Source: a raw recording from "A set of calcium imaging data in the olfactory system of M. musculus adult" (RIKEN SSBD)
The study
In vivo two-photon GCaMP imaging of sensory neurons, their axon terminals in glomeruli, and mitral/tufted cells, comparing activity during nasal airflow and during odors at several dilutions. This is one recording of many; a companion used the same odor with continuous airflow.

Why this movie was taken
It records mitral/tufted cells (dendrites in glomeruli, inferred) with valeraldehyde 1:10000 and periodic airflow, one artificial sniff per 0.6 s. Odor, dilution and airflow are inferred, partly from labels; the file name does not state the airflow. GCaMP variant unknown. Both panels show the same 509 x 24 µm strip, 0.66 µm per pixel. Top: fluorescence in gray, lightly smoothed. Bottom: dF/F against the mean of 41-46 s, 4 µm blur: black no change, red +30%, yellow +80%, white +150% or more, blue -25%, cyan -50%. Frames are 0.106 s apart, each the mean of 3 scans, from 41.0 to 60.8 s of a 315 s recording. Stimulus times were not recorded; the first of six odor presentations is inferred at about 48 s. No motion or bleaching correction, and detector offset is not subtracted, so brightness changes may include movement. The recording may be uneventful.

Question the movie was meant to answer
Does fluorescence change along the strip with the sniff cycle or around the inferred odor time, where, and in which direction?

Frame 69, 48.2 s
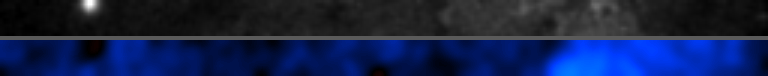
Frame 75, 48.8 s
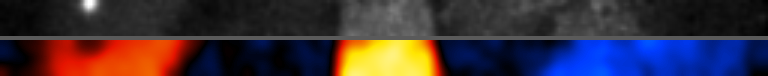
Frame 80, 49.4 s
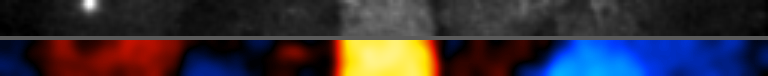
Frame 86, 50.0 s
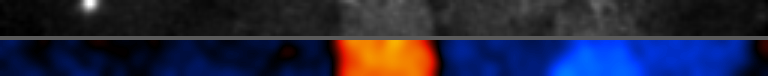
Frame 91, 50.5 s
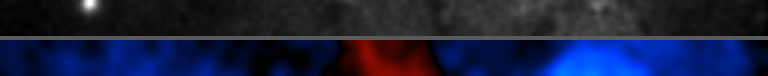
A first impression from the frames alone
Airflow rhythm weakens in one glomerulus only while other glomeruli burst to odor. Frames and notes: the sniff-following tufts peak at only about +8% and +13% during the two odor bursts. All 13 earlier peaks reach +21 to +29%, and the full rhythm is back by 50.2 s. The flank keeps its usual swing, so the loss is local. Inference: lateral inhibition, competition between airflow and odor drive, or a weaker mechanical pulse during odor delivery. Other work reports such suppression as uncommon in calcium signals.

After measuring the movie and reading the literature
Odor briefly damps one glomerulus's airflow rhythm
In one recording from a mouse smell centre, one cluster of nerve endings that pulses with every puff of air pulsed clearly less during the two puffs that carried an odor, while the equally rhythmic tissue beside it changed little and two other clusters lit up; the cause was not tested.

What is missing comes first: no airflow trace, odorless valve switch, sensory-terminal imaging or blocker exists for this recording, and only one of six presentations was supplied. The event can be measured; its cause cannot.

Artificial sniffing drives several parts of this strip of olfactory bulb every 0.6 s. The strongest follower by absolute signal is a glomerulus at x about 550-640 px. Outside the odor period a fixed sniff template explains 99.2% of its variance.

When the odor arrives, a glomerulus about 75 um away and an area at far left brighten strongly. In the same 0.1 s frame the sniff-follower falls below its template, reaching z -10 when it should peak, dips again on the second odor sniff, and is normal by the third. The loss occurs in 2 of 2 odor sniffs and 0 of 29 others: gain 0.78 and 0.81 (lowest other cycle 0.925), cycle mean down 15% and 14% (lowest other -4%), with each cycle left out of its own template. Peaks are +5% and +9%, against +18 to +25% for all 31 others. The whole cycle is displaced downward as well as shrunk.

The loss follows the glomerulus's outline and is not significant in the deeply rhythmic tissue to its right. 'Only' is too strong, though. The flank's second odor cycle is low (0.902; 1 of 29 others is lower), and the weakly rhythmic middle region also has low gain, without a fall in mean.

Could processing have made it? Averaging three scans can alter peak height, but the template compares each frame with its own phase, and all rows agree. The dF/F baseline divides by a constant and cannot create a two-sniff dip. The 20 s excerpt could hide that other presentations differ. Texture is stable, but the bead moved about 2 SD vertically and focus was not measured.

The continuous-airflow companion has no rhythm there and shows no decrease; the same glomerulus rises 17% and 21% at the two bursts. This weakens receptor-level inhibition, but also raises the possibility that the glomerulus reports valve-related flow changes.

My best account, suppression by odor-recruited bulb circuits, stands at about 45%, an altered mechanical pulse at 30%, and reduced sensory input at 20%. The neighbour is not shown to be the source; mapped lateral inhibition is sparse and independent of distance.

The nearest paper opened, PMC8059884, already reports odor suppression of mitral/tufted glomeruli, usually with reduced glutamate input. The likely source paper and Economo et al. 2016 could not be read. This is one clean example of a known kind.

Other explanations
1. Weaker or altered mechanical pulse while the odor line is open (about 30%). For: under continuous airflow this glomerulus blips up at both odor pulses (+17%, +21%), as a flow sensor might; the flank's second cycle is slightly low (0.902); different glomeruli may have different flow sensitivity. Against: a common 21-25% loss should show in the flank and does not. The cycle-by-cycle covariation test was uninformative: glomerulus and flank gains are uncorrelated at baseline (r = -0.06, 29 cycles). Needs a flow trace and an odorless switch; cannot be run here.

2. Inhibition or antagonism by the odor at this glomerulus's own receptor, or reduced transmitter release from sensory terminals (about 20%). For: reported in sensory neurons and in glutamate input to M/T cells. Against: the same odor raises the glomerulus under continuous airflow. Needs terminal imaging; cannot be run here.

3. Movement, focus, scatter, bleaching or blood flow (about 4%). Against: one-frame onset, recovery within one sniff, sharp outline, stable texture; scatter would add light. Bead y moved about 2 SD and focus is untested.

4. Sampling chance (under 1%): no other 11-frame window exceeds +/-2.8% against -13.9%.

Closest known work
Nearest opened: PMC8059884 (Moran et al. 2021; passages read). Glutamate and calcium imaging in M/T glomeruli: suppressive calcium responses in 1.8% of glomerulus-odor pairs under anaesthesia and 21% awake, nearly always without excitatory glutamate input, and consistent with inter-glomerular inhibition in a small fraction. Same: odor lowers M/T glomerular calcium. Left as new here: the reduction acts on an airflow-driven rhythm with strongly rhythmic tissue alongside nearly unchanged, and the companion under continuous airflow shows a rise; one case each.

PMC6474342 (Economo et al. 2016; tried, NOT readable): selective inhibition among glomeruli; PMC6597857 cites it for more suppression in awake mice or at 2 Hz artificial inhalation. May already contain this.

PMC6597857 (passages read): artificial inhalation; suppression sparse (9% of mitral, 2% of superficial tufted responses). Single cells, 0.25 Hz.

PMC11908152 (preprint; passages read): odor-suppressed M/T glomeruli in awake mice; no controlled airflow.

PMC6367436 (passages read): strong lateral inhibition from about 5% of surrounding glomeruli, no distance dependence to 1 mm.

PMC7335155 (passages read): antagonism in sensory neurons. PMC7378796 (passages read): sniff-locked GCaMP signals.

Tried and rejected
Pure time shift: rejected. Pure gain change of the swing: an offset of -12 to -15% is also needed; a 13-16% scaling of total brightness fits nearly as well. Strip-wide loss: rejected as a common 21-25% loss, but smaller losses in the flank or middle region are not excluded. In-plane motion: rejected; the first registration attempt failed on a software argument, rerun in a check. Shared baseline flow fluctuations: uninformative, no covariation. Suppression in the companion: not seen. Scatter as the cause of the companion's rise: unlikely in full, as tissue nearer the bright glomerulus (x 456-535) rises 0-5% averaged over four peak frames, but that tissue is noisier and its own second peak is +18%; the right flank also peaks at +9% and +25%, near its usual maximum of +23%.

